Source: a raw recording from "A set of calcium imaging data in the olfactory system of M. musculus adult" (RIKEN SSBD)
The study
In vivo two-photon GCaMP imaging of the adult mouse olfactory system, from sensory neurons to mitral/tufted cells, comparing activity during nasal airflow (natural breathing, artificial sniffing or continuous flow) and during odors at several dilutions.

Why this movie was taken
It is one trial of a series on mechanosensory (airflow) responses. It shows olfactory sensory neuron cell bodies in the olfactory epithelium of a living mouse (GCaMP variant not recorded; site and odor use inferred from the folder name 'OE_odor'). Artificial sniffing, one cycle per 0.6 s (inferred); an unnamed odor probably starts near 49 s (inferred, not recorded). Both panels show the same 509 x 24 µm strip, 0.66 µm per pixel. Top: fluorescence, fixed contrast, lightly smoothed. Bottom: dF/F against the 42-47 s mean, 3 µm blur: black no change, red +18%, yellow +48%, white +90% or more, blue -15%, cyan -30%. 282 frames, 0.106 s apart, each the mean of 3 scans, cover 30.0 to 59.8 s of a 60 s recording. No motion or bleaching correction; airflow may move the tissue. The trial was not chosen for its content and may be uneventful.

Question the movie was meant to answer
Does fluorescence in individual sensory neuron cell bodies change during artificial sniffing and around the probable odor time, and if so where, when and in which direction?

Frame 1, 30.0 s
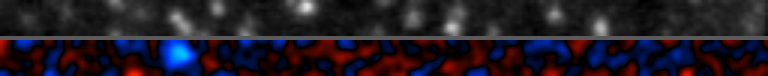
The strip holds the cell bodies of olfactory sensory neurons, bipolar cells that send a ciliated dendrite to the nasal mucus and an axon to the olfactory bulb. From other work, each mature neuron usually expresses one odorant receptor type. Receptor binding raises cAMP through Golf and adenylyl cyclase III, opening CNG channels. The resulting depolarization, boosted by chloride efflux, drives spikes and calcium entry at the soma, which GCaMP reports. Some of these neurons also respond to mechanical pressure, apparently through the same cAMP cascade, so airflow alone may excite a subset. This trial tests that with artificial sniffs, about one per 0.6 s, and later probably an odor.

Around a dozen or more somata stand out from a dim background, their brightness reflecting resting calcium, GCaMP expression and focal depth together, so bright need not mean active. Most sit near their later 42-47 s level, with only weak, patchy deviations that look like noise. One cell left of centre is the exception, roughly 30% dimmer than in that reference window. Its calcium is probably lower now than it will be then, although tissue drift could also explain this. A single frame cannot show whether any neuron follows the sniffs.

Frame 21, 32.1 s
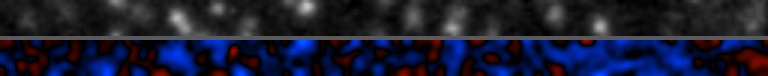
The epithelium is already being moved by each artificial sniff: many somata and the dim tissue between them dim and recover together about every 0.6 s. In the bright soma near the centre the swing is only about 5% either side of its mean. Neurons carrying different receptors would be unlikely to change calcium in step with the tissue around them, so most of this rhythm is probably a small focus shift, though a weak calcium response could hide in it. The dimming at 32.1 s is one deep trough, when the bright central soma falls about 15%.

The neuron that began well below its later level, left of centre, eases unevenly from about 25-30% to nearer 15% below over 2 s. A gradual rise in somatic calcium would fit, for instance after an earlier lull, but so would slow drift in depth. No other soma shows a clear, lasting rise over roughly three and a half sniffs, so airflow is not strongly exciting these cells.

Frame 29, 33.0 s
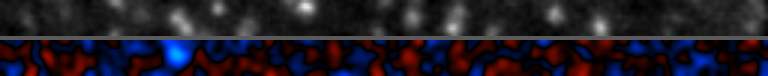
The neuron left of centre keeps its deficit without a real new trend. Its signal wanders around 10-20% below its 42-47 s level, and the drop to nearly 25% at 33.0 s is a single-frame flicker within that scatter rather than calcium falling back. My earlier gradual climb is therefore small: about 18% below on average around 31.5 s and 14-16% below since 32 s. The deficit is confined to the upper part of what looks like an elongated soma, or two touching cells, while the lower part stays within a few percent of reference. Low spontaneous firing in the upper cell would fit, and so would that part lying slightly out of focus.

The sniff-paced dimming continues, with another shared trough near 32.8 s that reverses within about 0.2 s. Such brief, shared changes still look like tissue movement. No other soma shows a lasting rise, so airflow evokes no clear excitation.

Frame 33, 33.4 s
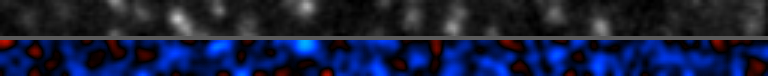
Most of the sensory neurons dim together within about 0.1 s at 33.4 s, which is more likely the epithelium shifting than calcium falling. The bright soma near the centre drops to roughly 25% below reference, several other somata to about 15%, and the dim tissue between them loses less. Somatic calcium clearance and GCaMP decay usually take hundreds of milliseconds, so such an abrupt, shared loss fits a brief change in focal depth. The dip falls on the trough of the 0.6 s sniff rhythm but is several times deeper than a usual trough, so an extra movement, perhaps a breath or a twitch, probably adds to the push of the airflow.

The upper part of the neuron left of centre does not dim; its deficit stays near 13%. A cell at a slightly different depth could move into focus as its neighbours leave it, so part of its wandering may be mechanical. No neuron shows clear airflow-evoked excitation.

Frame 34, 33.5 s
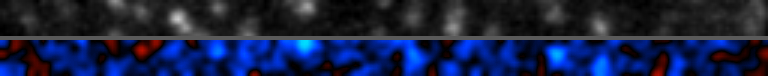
The shared loss of fluorescence carries on for a second frame and deepens slightly, so the sensory neurons are probably still displaced from their reference depth rather than all losing calcium. The bright soma near the centre reaches nearly 30% below its 42-47 s level, and two somata farther right drop to roughly 20-25% below. The dim tissue between cells also loses signal.

A few cells go the other way. The upper part of the neuron left of centre eases to about 10% below reference, and a dim soma to its left, toward the end of the strip, sits about 10% above. Opposite changes at the same moment suit cells lying on different sides of the focal plane; a uniform drop in excitation or detection would dim every cell alike. Like the trough at 32.1 s, which also held for two frames in the central soma, this looks mechanical, only stronger. No neuron shows convincing airflow-evoked excitation.

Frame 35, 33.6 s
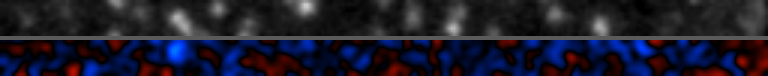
The sensory neurons return together most of the way to resting fluorescence within about 0.1 s, so the epithelium has probably settled back toward its reference depth after roughly 0.2 s of displacement. The bright soma near the centre recovers from nearly 30% to about 9% below its 42-47 s level, and the somata farther right and the dim tissue between cells recover with it. Calcium entry can raise GCaMP quickly, but simultaneous recovery without overshoot, in cells and surrounding tissue alike, points to movement.

The upper part of the neuron left of centre again moves slightly the other way, from about 10% to 16% below reference, and the dim soma farther left loses its brief gain. The change in the elongated cell is barely beyond its frame-to-frame scatter, but it fits a different depth. Its persistent deficit could still include lower calcium. No neuron shows clear airflow-evoked excitation.

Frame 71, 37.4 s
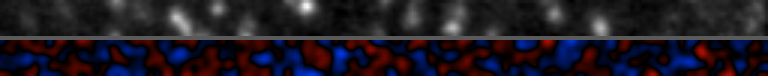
The neuron left of centre moves closer to its later resting level, mostly in one step. The upper part of its soma stays about 16% below reference through 34-35 s, then rises to about 5% below by 36 s and holds within a few percent of that. A rise in somatic calcium after a quieter period would fit. Slow depth drift is about as likely, because several other somata, including the bright central one, also gain a few percent over the same two seconds.

The sniff-paced swing continues through about six cycles in many somata and the tissue between them, in step and with no visible lag, while the upper elongated cell and a dim soma to its left tend to swing oppositely. That pattern suits focus moving with each sniff. Brief brightenings in two somata farther right, at 34.2 s and 34.9 s, are single-frame crests of this swing, not responses. No neuron shows sustained excitation.

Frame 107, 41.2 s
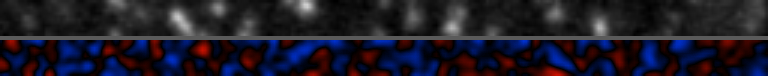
The sensory neurons stay at rest through about six more sniff cycles, with no soma showing a lasting rise in calcium. What does change is the sniff-paced swing: the bright soma near the centre and several somata farther right dim and brighten about 5% either side of their mean every 0.6 s, together with the tissue between them. The dips of about 10% in the bright soma around 40.0-40.6 s are troughs of this cycle. Averaged over whole cycles the epithelium stays within about 1% of its 42-47 s level, so there is no sustained loss of focus or suppression of firing.

The neuron left of centre did not finish its recovery: its upper part averages about 5-8% below reference, while its lower part sits at reference. Slightly lower calcium or a small depth offset could both explain that. Any calcium response to single sniffs must be smaller than this mechanical swing.

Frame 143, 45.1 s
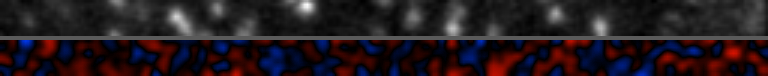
The sensory neurons remain near resting calcium through about six more sniff cycles, with no soma showing a lasting rise. The upper part of the neuron left of centre is still about 10% below reference at 41.9 s and reaches it by 42.5 s, where it stays apart from scatter. This ends its long deficit without showing whether calcium or depth caused it. The bright soma near the centre also dims by about 9% at 41.9 s, but that is an ordinary trough of the sniff-paced swing.

From 42 s the frames fall inside the reference window itself, so closeness to zero is partly built in. The shared swing continues around a level baseline, which neither rises nor falls when averaged over whole cycles. This leaves a steady baseline before the probable odor: airflow moves the tissue at each sniff but brings no lasting calcium load to any soma.

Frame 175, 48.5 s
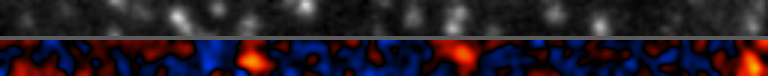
Three separate neurons begin to take up calcium at about 48.4 s, the first strong cell-specific rise in this trial. They are the dim soma between the elongated neuron left of centre and the bright soma near the centre, the upper member of the touching pair right of centre, and a dim soma at the far right end. Each is near reference at 48.2 s and roughly 25-35% above it two to three frames later, while most other neurons stay near rest. Such selectivity, well beyond the shared sniff-paced swing, fits a few receptor types being engaged.

The rise slightly precedes the probable odor time of 49 s, but that time is itself inferred. In two other trials of this same field the same three neurons rise within about 0.1 s of this moment, so a timed stimulus is far likelier than spontaneous firing. The rise has lasted only two or three frames, so its duration is still open.

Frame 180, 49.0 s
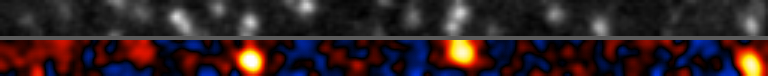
The three neurons keep loading calcium over half a second, so this is a sustained response rather than a flicker. The soma between the elongated neuron and the bright central one rises fastest, from about 35% above reference to roughly 80-90% by 48.7 s, where the dF/F display saturates; its raw fluorescence is still climbing at 49.0 s. The upper cell of the touching pair and the far-right cell climb more slowly, both to about 75% by 49.0 s. Two dim somata toward the left end begin to follow, reaching about 12-17%.

The pair's lower cell and most other somata stay near rest, which makes a focus shift unlikely. After some 18 s of sniffing without such a response, odor is a better explanation than airflow alone. The likely cascade is receptor binding, cAMP, CNG and chloride currents, then spikes that bring calcium into the soma. The differing speeds could reflect receptor sensitivity or local odor access.

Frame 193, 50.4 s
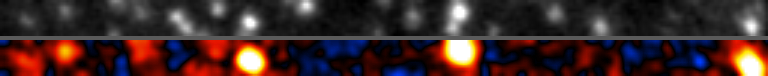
The three strong neurons go on loading calcium for over a second, so odor drive probably continues across about two sniff cycles. All reach the 90% dF/F display limit by about 49.4 s, but their raw fluorescence keeps rising, to roughly three to four times rest as displayed by 50.4 s. The far-right cell is the slowest. GCaMP's slow decay and calcium clearance would smooth separate bursts into such a climb.

A fourth, dim neuron near the left end joins from about 49.0 s, reaches about 40% by 49.3 s and then fluctuates around 27-40%. Weaker, later rises follow in its neighbours: about 25% in the soma between it and the elongated neuron, nearly 20% in the soma just beyond that neuron, 13-15% at the left end, and about 9% in the lower elongated cell. Each is centred on a soma, so weaker receptor activation fits better than a focus shift. The upper elongated cell and the bright central soma stay near rest.

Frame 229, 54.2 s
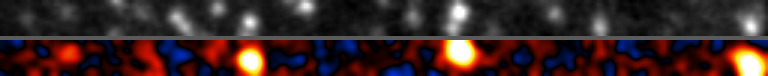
The three strongly responding neurons reach their highest calcium around 51-52 s and then begin a slow decline, although all stay above the 90% dF/F limit. The soma left of the bright central one loses saturated area first, and the upper cell of the touching pair and the far-right cell follow within about a second. By 54.2 s each keeps roughly 80% of its peak rise. The odor probably still drives them, and slow clearance and GCaMP decay could also prolong the signal.

The weaker neurons peak at about the same time but fall faster: the one near the left end reaches about 45% at 51 s and eases to about 20-25%, and its weaker neighbours fall too. Calcium-calmodulin feedback reduces CNG current, though its importance for adaptation is disputed (PMC8046925), so adaptation is plausible, but so is waning odor.

The upper elongated cell averages only about 5% below reference, while its lower part rises about 10%. Slight movement is likelier than odor suppression.

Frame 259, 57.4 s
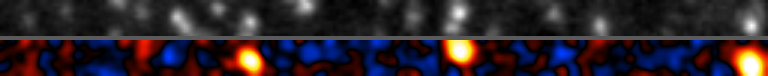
The odor-responsive neurons are clearing calcium, about 9 s after the response began, though the strong ones stay well above rest. By 57.4 s the soma left of the bright central one and the upper cell of the touching pair keep roughly 55-60% of their peak rise, and the far-right cell about 70%. The weaker neuron near the left end slides from about 18-20% above reference to about 11% averaged over a sniff cycle, still above noise, and its neighbours fall with it.

Waning odor, or adaptation that reduces CNG current, would let extrusion outpace calcium entry; the frames cannot separate these. In mouse sensory neurons the exchanger NCKX4 helps end and adapt the response (PMC8046925).

The sniff-paced swing persists, and the slight dimming of the strip and the bright central soma at 57.4 s is one of its troughs. Averaged over whole cycles the unresponsive somata stay level, so the decline is not explained by loss of focus.

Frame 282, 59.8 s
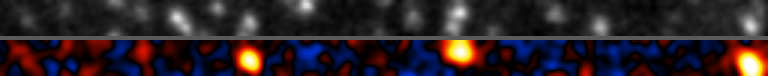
The odor-responsive neurons still hold calcium well above rest when the movie ends, about 11 s after their response began, so clearance is incomplete and weak drive may persist. All three strong responders continue to decline together. The soma left of the bright central one and the upper cell of the touching pair keep about half of their peak rise at 59.8 s, and the far-right cell nearer 60%. The weaker neurons near the left end average about 5-10% above reference, while the soma just right of the elongated neuron is back at rest.

Tissue and the bright central soma go on dimming and recovering together with every sniff, in the same 0.6 s rhythm as before the response. Airflow therefore moves the epithelium throughout.

Overall, this trial supports a selective, sustained rise in three neurons and weaker rises in about four or five more, probably odor-driven, without clear excitation by airflow alone.

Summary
Each olfactory sensory neuron usually expresses one odorant receptor type (known from other work). Receptor binding raises cAMP, CNG and chloride currents depolarize the cell, and spikes bring in the somatic calcium that GCaMP reports.

From 30 to 48 s the neurons stayed near rest while a shared swing of about 5% either side of the mean ran through many somata and the tissue between them every 0.6 s. It had no visible lag between cells and was opposite in a few, so it is mainly focus moving with each artificial sniff. The dip at 33.4-33.5 s was an unusually deep trough. The upper part of the elongated neuron left of centre began about 25-30% below its later level and reached it by about 42.5 s.

At about 48.4 s three separate neurons began to load calcium. They passed the 90% display limit by 49.4 s, and raw fluorescence peaked near 51-52 s at roughly three to four times rest as displayed. Weaker neurons joined around 49-50 s: one near the left end reached about 45%, and three or four more about 10-30%. All then declined, the strong ones to about half to 60% of their peak rise by 59.8 s. Most neighbours right of centre did not join, so selective odor activation is likely. Waning odor, adaptation and slow clearance could all shape the decline.

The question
The movie mostly answers this. Around the probable odor time, fluorescence clearly rises in three somata: the one left of the bright central cell, the upper cell of the touching pair and the far-right cell. The rise starts at about 48.4 s, is strong at 50.4 s and persists at 59.8 s. Weaker rises are centred on several somata in the left third. In two other trials of this field the same strong and weak cells rise at nearly the same time, which supports a timed stimulus. That it is an odor remains inferred.

Sniffing is visible as the 0.6 s swing, but it brought no lasting rise in any soma before 48 s (41.2 s is typical). A small sniff-locked calcium response could hide beneath the movement. Relative to each strong cell's brightness, the swing did not clearly grow during its response. No decrease is convincingly neural: the drop at 33.5 s looks mechanical, and the elongated neuron's early deficit (30.0 s) is ambiguous.

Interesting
1. The strong responders were not the brightest cells at rest; the bright central soma stayed unresponsive. Bright cells may be unhealthy or GCaMP-saturated, or simply carry other receptors. Low baselines inflate dF/F, but the responders also brighten strongly in raw fluorescence. Confidence is low with so few cells. Test: apply an odor panel, then forskolin or high potassium, and relate response size to resting brightness.

2. The weak responders started later and faded faster: the one near the left end kept about a fifth of its peak by 59.8 s, against half or more in the strong three. Lower receptor affinity, faster adaptation or falling odor could explain this, and GCaMP saturation in the strong cells could exaggerate it. Confidence is moderate for the difference, low for the cause. Test: vary concentration and duration while recording odor with a photoionization detector.

3. The elongated neuron's two parts behaved differently: they swung oppositely with the sniffs, and only the lower one rose, by about 10%, after 49 s. Two cells at different depths seem likelier than one with uneven calcium, with moderate confidence. Test: take z-stacks and co-image a calcium-insensitive red marker.

